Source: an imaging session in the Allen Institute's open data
# One visual cortex neuron, and the inputs it hears when the mouse runs

Running is usually said to turn up the volume in mouse visual cortex. In the neuron described here, that depended on what was on the screen. During a shifting pattern of stripes, running nearly tripled its activity. During a feature film, running added nothing measurable.

The cell's synapses showed a second pattern. Five inputs, spread over three dendrites, released glutamate together in brief bursts, more often when the mouse ran. The bursts were common on a grey screen and during the film, and rare during the stripes. So the stimulus and the animal's state together shaped which of this neuron's inputs were active, while the average input changed far less than the output. All of this comes from one cell in one mouse, watched for 65 minutes.

## The cell and the experiment

A pyramidal neuron in the upper layers of primary visual cortex receives thousands of excitatory synapses, from neighbouring cells, deeper layers, the thalamus and other cortical areas. It reduces them to one train of spikes. Most recordings see only that output. This one also saw a small sample of the input.

The neuron carried two fluorescent sensors. A green one, iGluSnFR4f, reports glutamate arriving at the membrane and can resolve single synapses (Aggarwal et al., 2025, Nature Methods). A red one, RCaMP3, reports the calcium that enters when the cell fires. A random-access two-photon microscope scanned strips of dendrite at two depths, roughly 80 to 240 times a second.

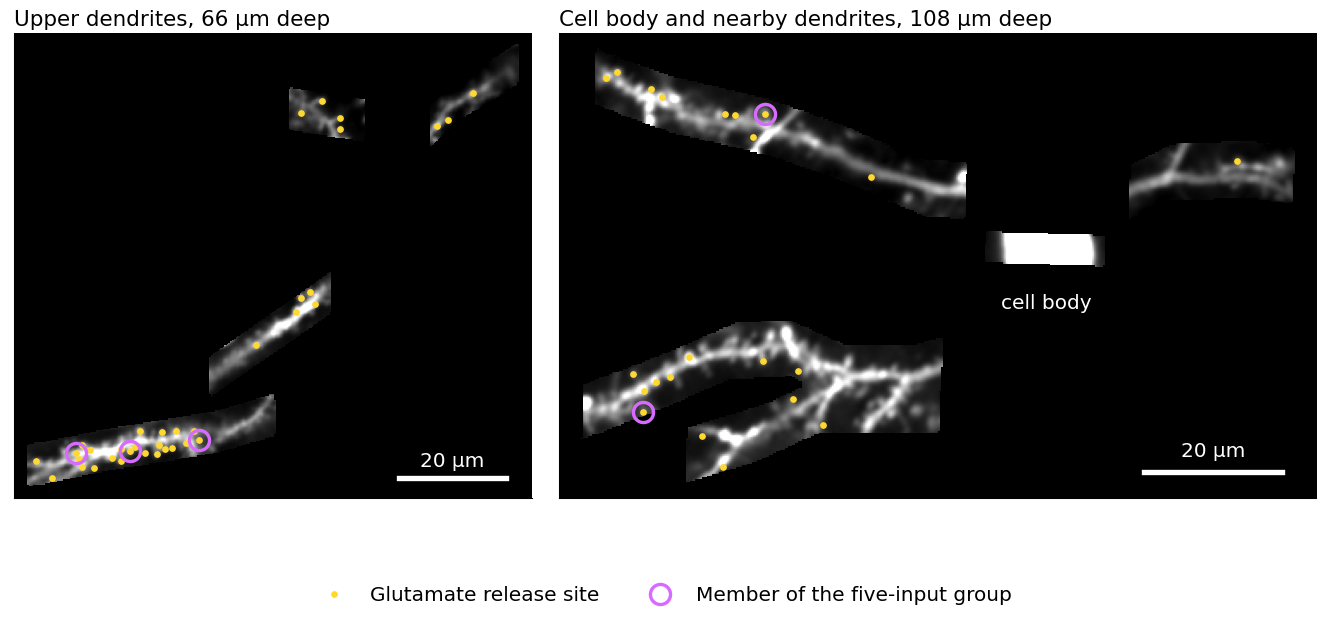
The cell body lay 108 µm deep in the left primary visual cortex of a four-month-old wild-type male. Its depth and spiny dendrites suggest a pyramidal cell near the top of layer 2/3. The dendrites held 58 distinct sites of glutamate release, 36 in the upper plane and 22 at the level of the cell body. I call these inputs, though a site may occasionally blend two synapses or lie on another cell's passing branch.

The cell body produced 1,001 calcium events, about 17 a minute. Each is a rapid brightening of at least 30%, probably one spike or a short burst. The upper dendrites followed closely: 98% of large events in the cell body appeared there, and 99% of large events there had a partner in the cell body. Both planes therefore appear to show the same neuron, with spikes probably spreading back into its branches.

The head-fixed mouse had no task and was free to run on a disc. It saw gratings drifting in eight directions, 20 times each. It also saw three minutes of the film *Touch of Evil*, shuffled versions of the same clips, and five minutes of "zebra noise", a pattern of continually changing stripes, each five times. The screen was grey for about four minutes, mostly in short gaps and blank trials between gratings. Running was recorded for the first 40 minutes, and the mouse ran for 48% of that time.

## 1. Running amplifies noise and gratings, but not film

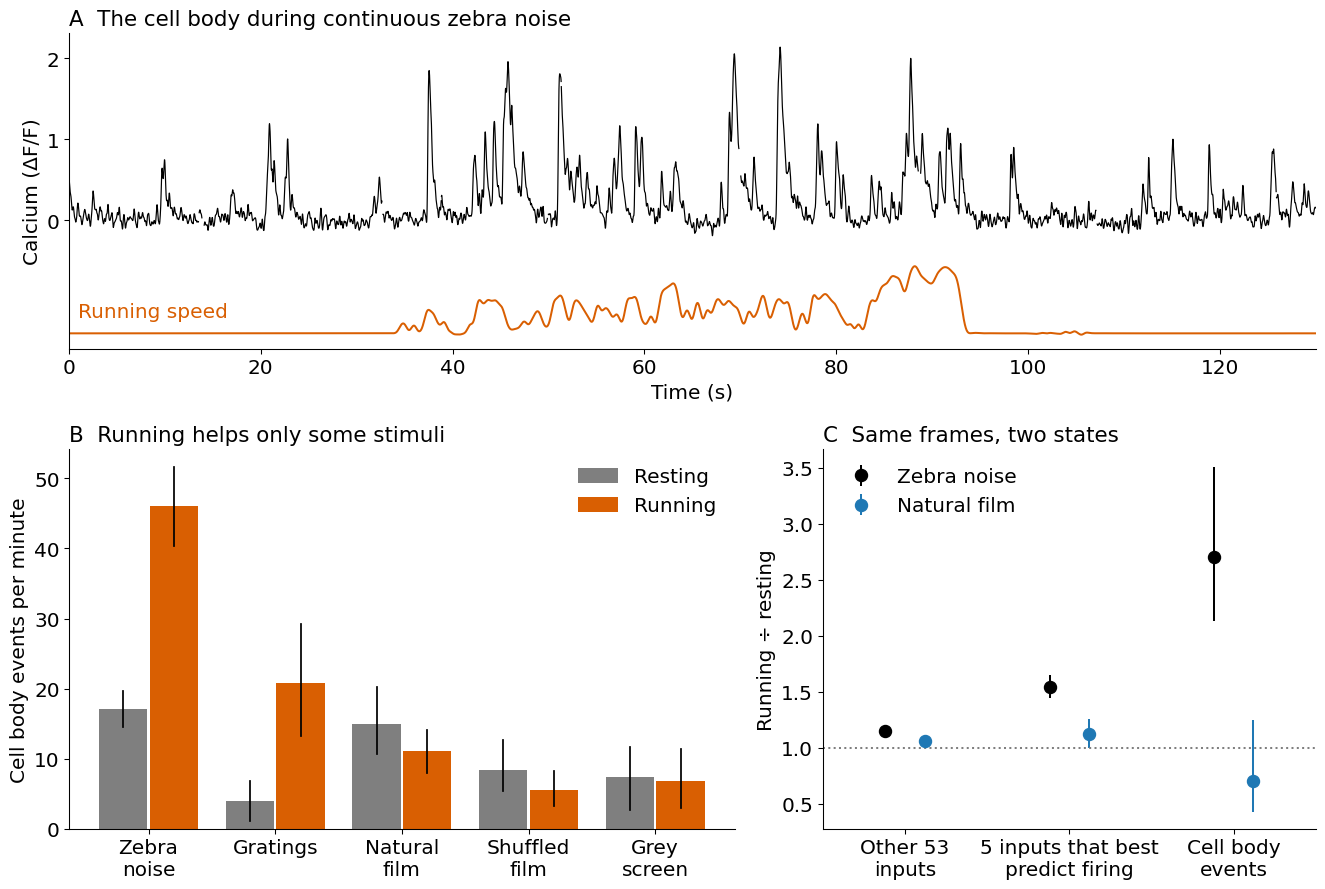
During zebra noise the cell produced 17 events a minute at rest and 46 while the mouse ran. During gratings it went from 4 to 21, with only about a minute of rest sampled. During the film it went from 15 to 11, during shuffled film from 8 to 6, and on a grey screen it stayed near 7 (panel B; error bars are 95% intervals). The two decreases are within chance. The difference between running's effect on noise and on film is not (p < 0.01).

A resting mouse would thus have suggested a cell that likes noise and film about equally. A running mouse revealed a fourfold preference for noise.

The mouse did not simply happen to run during the better parts of the stimulus. For identical frames seen in both states, running multiplied the event rate by 2.7 in noise (95% interval 2.2 to 3.6) and by 0.7 in film (0.4 to 1.2). The mouse ran more early in the session, so the film comparison is largely early running against later rest. Within the same half-minute, however, the factors were still 2.8 and 0.6. The mouse also ran about twice as fast during film as during noise, but the preference for noise held at matched speeds. Brain movement is an unlikely cause, since it should disturb film and noise alike.

One simple explanation is that running multiplies strong responses and the film was too weak. The evidence leans against this. The weaker half of the noise drove the resting cell no more than the film did, yet running raised that response from 14 events a minute to 28.

Other work shows that running's effect depends on visual context (Pakan et al., 2016, eLife). In particular, running strengthens the responses of somatostatin-expressing inhibitory cells to large stimuli (Dipoppa et al., 2018, Neuron). My guess is that running adds both excitation and inhibition here, and that excitation wins only for some images. The stimuli differed in size and probably in contrast and motion, so naturalness itself need not be what matters. Without a measure of pupil size or gaze, running also stands for the arousal and eye movements that accompany it.

## 2. Running changes the mix of inputs more than the total

Running raised the average glutamate signal by only 18% during noise and 6% during film. Clear release events, which stand above the measurement noise, became 13 to 20% more frequent during noise and no more frequent during film. These averages hide large differences between inputs. Across all stimuli, running strengthened 27 of the 58 and weakened 6.

Part of the stimulus-specific boost was already present in the input (panel C above). The five inputs that best predicted firing, judged from a separate part of the session, gained 54% from running during noise and 13% during film. The other 53 gained 15% and 6%. Two of the five accounted for most of this, each doubling its signal during noise. Some of the cells that contact this neuron therefore seem to share its dependence on context, and a spike threshold could enlarge their increase into a near tripling of output.

Neighbouring inputs could carry opposite messages. One fell by 59% during running, while another less than 5 µm away on the same branch rose by 65%. The first dropped within about half a second of the mouse setting off, and built up again over roughly two seconds after it stopped. A shift in focus may add to this, because the site also dimmed by about a fifth during running. Its slow recovery, after the tissue had settled, suggests an axon that is most active at rest. This single input distinguished running from rest in 69% of half-second intervals, and all 58 together did so in 82%, where chance is 50%.

## 3. Five scattered inputs burst together, but rarely during stripes

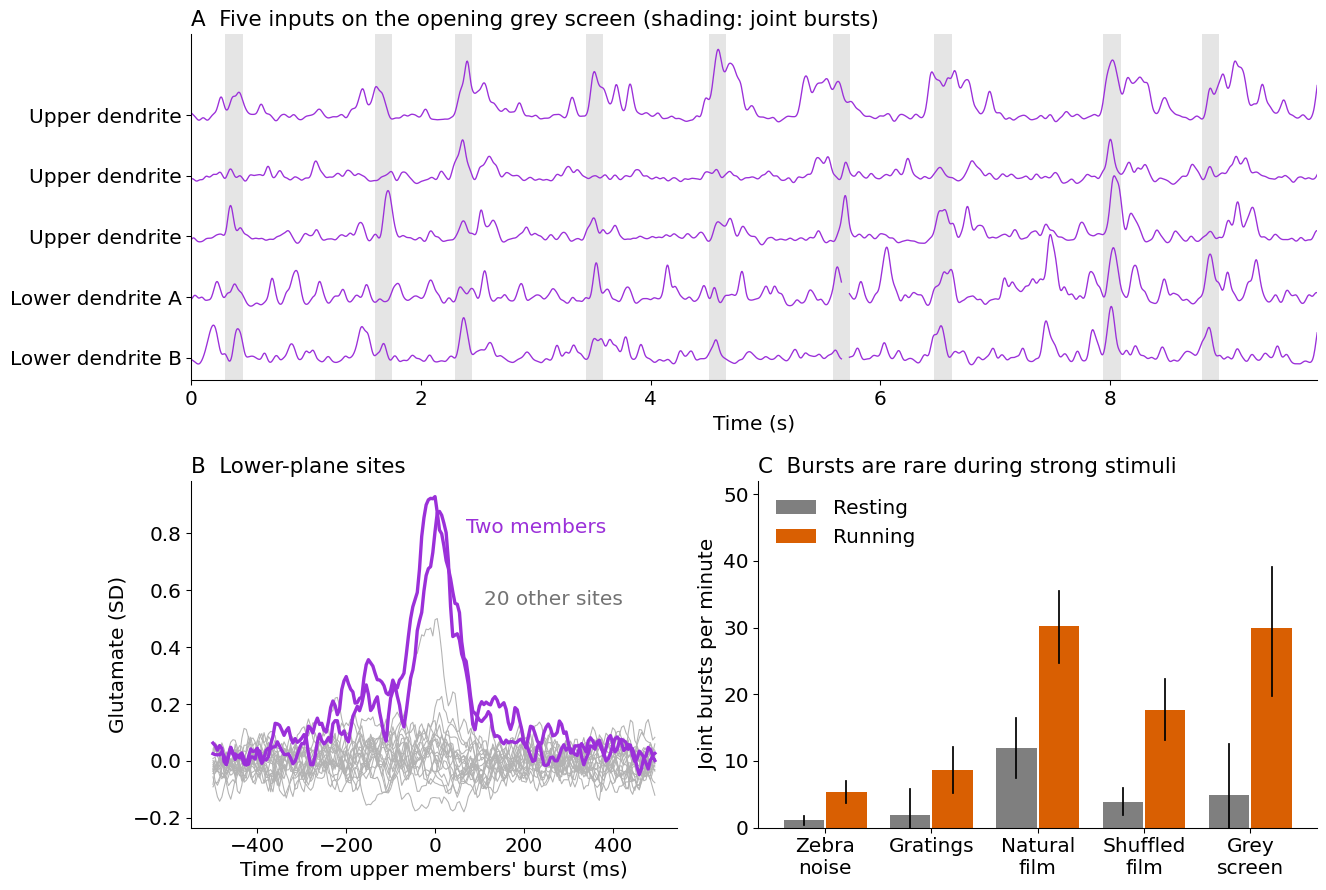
Most inputs fluctuated almost independently. With the repeatable response to the stimulus set aside, pairs more than 3 µm apart had a mean correlation of 0.01. Among five particular inputs it was 0.13, and the same five stood out separately in each half of the session. Three lay on one stretch of upper dendrite, 10 to 23 µm apart. The other two lay 42 µm deeper, on two different dendrites.

Their shared activity came in bursts about 100 ms wide (panel A shows an unusually busy stretch). At least three of the five were strongly active together 10 times a minute, against 3.5 expected from coincidence. When the upper members burst, the two lower members joined in, while nearly all the other lower sites stayed flat (panel B). Light or glutamate spreading between sites cannot bridge such distances, and measured brain movement explained essentially none of the correlation. The group's edge was soft, with two further inputs taking part more weakly.

The group was quietest during gratings and noise, the stimuli that drove the other inputs hardest. It burst 20 times a minute on a grey screen, 19 during film, 12 during shuffled film, 6 during gratings and only 2.6 during zebra noise. Each of the five gave 22 to 58% less signal during noise than on grey, whereas the typical input gave 12% more. Only one of them was tuned to grating direction.

Running raised the burst rate under every stimulus: from 5 to 30 a minute on grey, from 12 to 30 during film, and from 1 to 5 even during noise (panel C). The film did not set their timing. A burst recurred at the same moment of another showing 7% of the time, against 6% by chance. Bursts also continued through blank trials, so they were more than responses to a grating switching off.

The cell fired with them only occasionally. It produced an event within 100 ms of 13% of bursts, against 5% at nearby times. About 22% of its events during film coincided with a burst, three times the chance level, compared with 4% during noise. Running more than doubled the bursts during film without raising the cell's output. But with so loose a link, the extra bursts would add only one or two events a minute, too few to detect here.

Groups of cells that fire together, spontaneously and during stimulation, are well known in layer 2/3 (Pérez-Ortega et al., 2021, eLife). These bursts may be such a group, seen from the receiving end. Its preferences recall those of VIP interneurons, which are active during running and favour weak contrast (Millman et al., 2020, eLife), although the film's contrast was not measured. One guess is that those interneurons release a small set of excitatory cells from inhibition whenever the mouse runs through a weak visual scene. A common drive from the thalamus or from eye movements would also fit. So would one branching axon with unreliable release, although the loose timing among members makes several cells seem more likely.

## 4. Inputs largely keep their partners with or without a stimulus

Weak as the other correlations were, their pattern was stable. Pairs that fluctuated together on the grey screen also did so from trial to trial during stimulation. The two patterns matched with a correlation of 0.70 for film and 0.52 for noise, where chance was below 0.1. Without the pairs inside the five-input group, the figures were still 0.62 and 0.52. That group was itself an exception, as its correlation fell from 0.18 on grey to 0.04 during noise. The grey-screen pattern was less like the pattern of shared responses to the noise itself (0.34), and some of that likeness may be leftover trial-to-trial variation.

Position on the dendrite said little about partnership. Sites 1 to 2 µm apart had a correlation of 0.08, a range at which their light can overlap. Beyond 3 µm, sites on the same branch were at 0.01 to 0.02, barely above the 0.009 for different branches. The likely reason is that partnerships are set by connections among the cells that send the axons, or by input those cells share, and this wiring persists whatever the screen shows. Where those axons land seems to matter little at this scale.

## 5. A handful of inputs predicts the cell's firing best

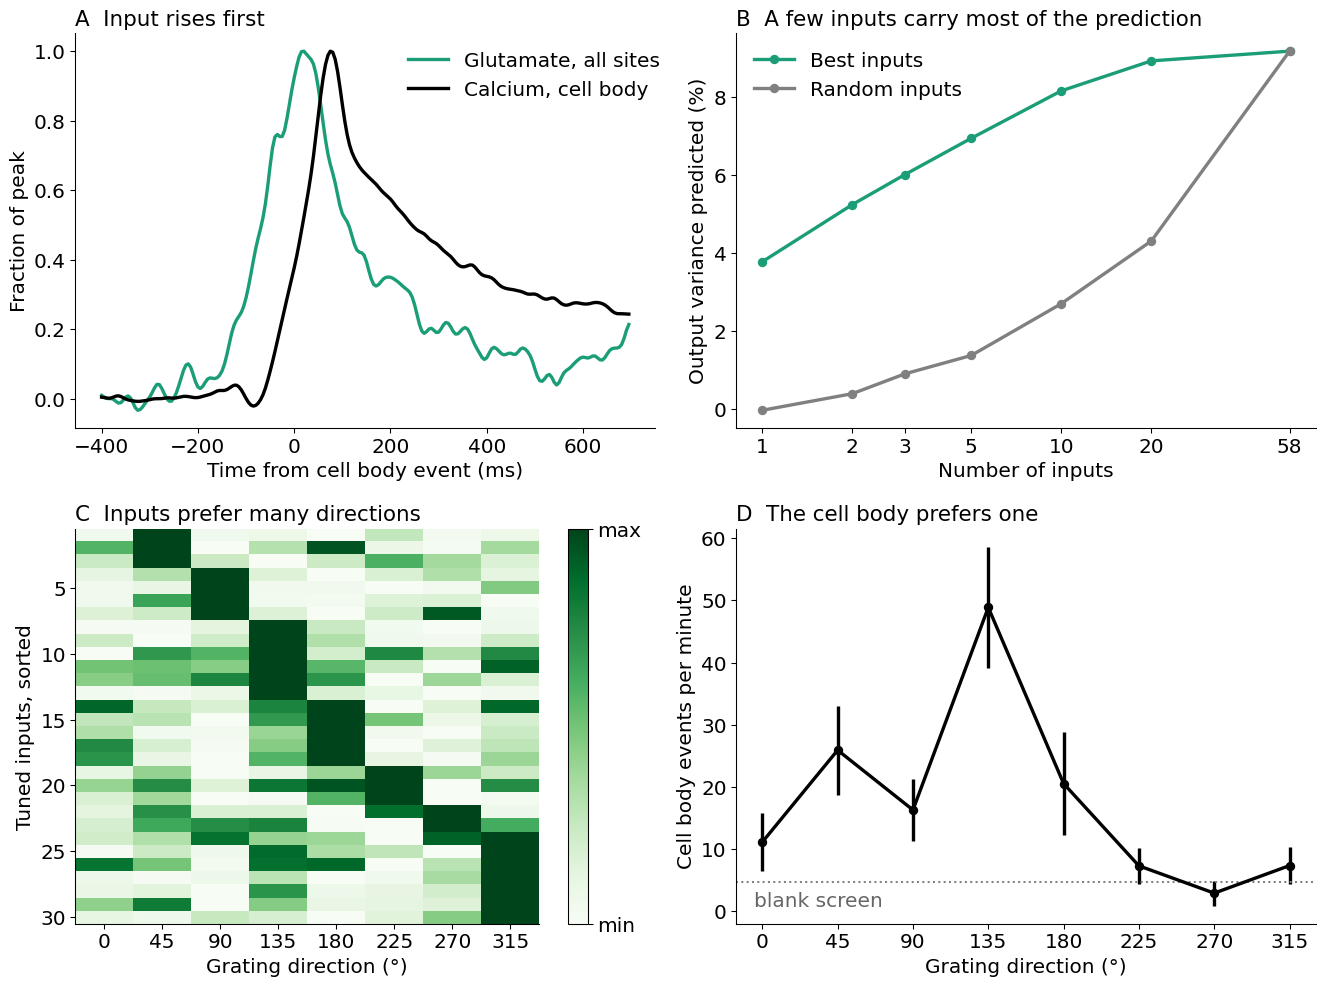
Glutamate rose before the cell's calcium did. The pooled input reached half its peak about 85 ms before calcium in the cell body (95% interval 73 to 101 ms; panel A). Some of this lead reflects the slower calcium sensor, so it is not a synaptic delay. It does show that the input signal is more than red light leaking into the green measurement, which would follow the calcium. Thirty of the 58 inputs were reliably raised around events, and one was lowered.

Together the inputs predicted 9.2% of the moment-to-moment variance in output, on stretches of the session not used to weight them. They did much better during noise (about 12%) than during film (3%). Overall, the best single input gave 3.8% and the best five gave 6.9%, while five chosen at random gave 1.4% (panel B). The one best input did nearly as well as all 58 added with equal weight (4.4%). Nor was this simply a shared response to the screen, since the inputs still predicted 6.2% of the cell's departures from its usual response.

The best predictors were not the most faithful reporters of the stimulus. The top five ranked between 10th and 24th in how repeatably they responded to noise. The two qualities were related overall, but loosely (rank correlation 0.38).

One synapse among thousands is unlikely to cause 4% of a cell's output. More probably, each good predictor belongs to a set of cells that fire together and make many unseen contacts on this neuron. That fits the finding that cells with similar responses are the most strongly connected in visual cortex (Cossell et al., 2015, Nature). The glutamate signal shows release, however, and says nothing about how strongly a synapse moves the cell's voltage.

## 6. The pooled inputs hint at the cell's orientation, but not its direction

The cell preferred gratings drifting at 135°. It gave 49 events a minute for that direction, 7 for the opposite direction and 5 for a blank screen (panel D above).

Its inputs were far more varied. Thirty of the 58 were tuned, and their preferences covered seven of the eight directions (panel C). Tuned inputs within 5 µm of one another differed in preferred orientation by 45° on average, no closer than random pairs. Such mixing is the usual finding in mouse visual cortex.

The cell's own axis of motion was modestly favoured, with 13 of the 30 tuned inputs where 7 or 8 would be expected (p = 0.02). But these split evenly, six for the cell's direction and seven for the opposite one. Summed glutamate rose 30% above blank for the preferred direction and 24% for its opposite, against a sevenfold difference in output. Even the two directions at right angles gave about 20%.

The single best predictor of firing did share the cell's preference, rising 91% for 135° and only 7% for the opposite direction. The other good predictors did not, and giving them all more weight did not improve the overall match. The direction preference may come from a few such inputs, from a steep threshold, from the relative timing of excitation and inhibition, or from the great majority of synapses that were out of view.

Their variety made the inputs jointly very informative. From one two-second presentation, the 58 inputs identified which of eight directions had been shown 83% of the time, where chance is 12.5%. Ten random inputs reached 42% and twenty reached 60%. The best three reached 67%, and the best ten matched the whole set. The cell body's response alone gave about 20%, the same as one typical tuned input.

## 7. Noise drives the inputs more repeatably than film does

Zebra noise evoked a repeatable time course in 52 of the 58 inputs, the film in 38 and the shuffled film in 21. The longer duration of the noise was not the reason, because its first three minutes still drove 51. Single showings were nonetheless very variable. The median input's correlation between repeats was 0.07 for noise, 0.03 for film and 0.01 for shuffled film, although the best input reached 0.47. Measurement noise lowers all these values.

The cell body followed the same order, at 0.17, 0.06 and 0.02. Shuffled film drove it no more than a grey screen did, 7 events a minute against 8. If the shuffled clips change from frame to frame, as their name implies, they may change faster than the cells feeding this neuron can follow.

## What this cell suggests

In this neuron, running had at least two effects on excitatory input. During zebra noise it raised the average input modestly and doubled two inputs closely tied to firing, and the cell's output nearly tripled. With a blank screen or the film, it brought out a group of inputs that burst on their own schedule, and output did not measurably rise. The two sets overlap, since one of the doubled inputs belonged to the bursting group and the other was one of its weaker partners.

Whether other neurons behave this way is unknown. The 58 sites are a small sample biased towards active synapses, and inhibition was invisible. The testable expectation is that the surrounding network holds small groups of excitatory cells that burst during running and fall quiet under strong visual patterns.

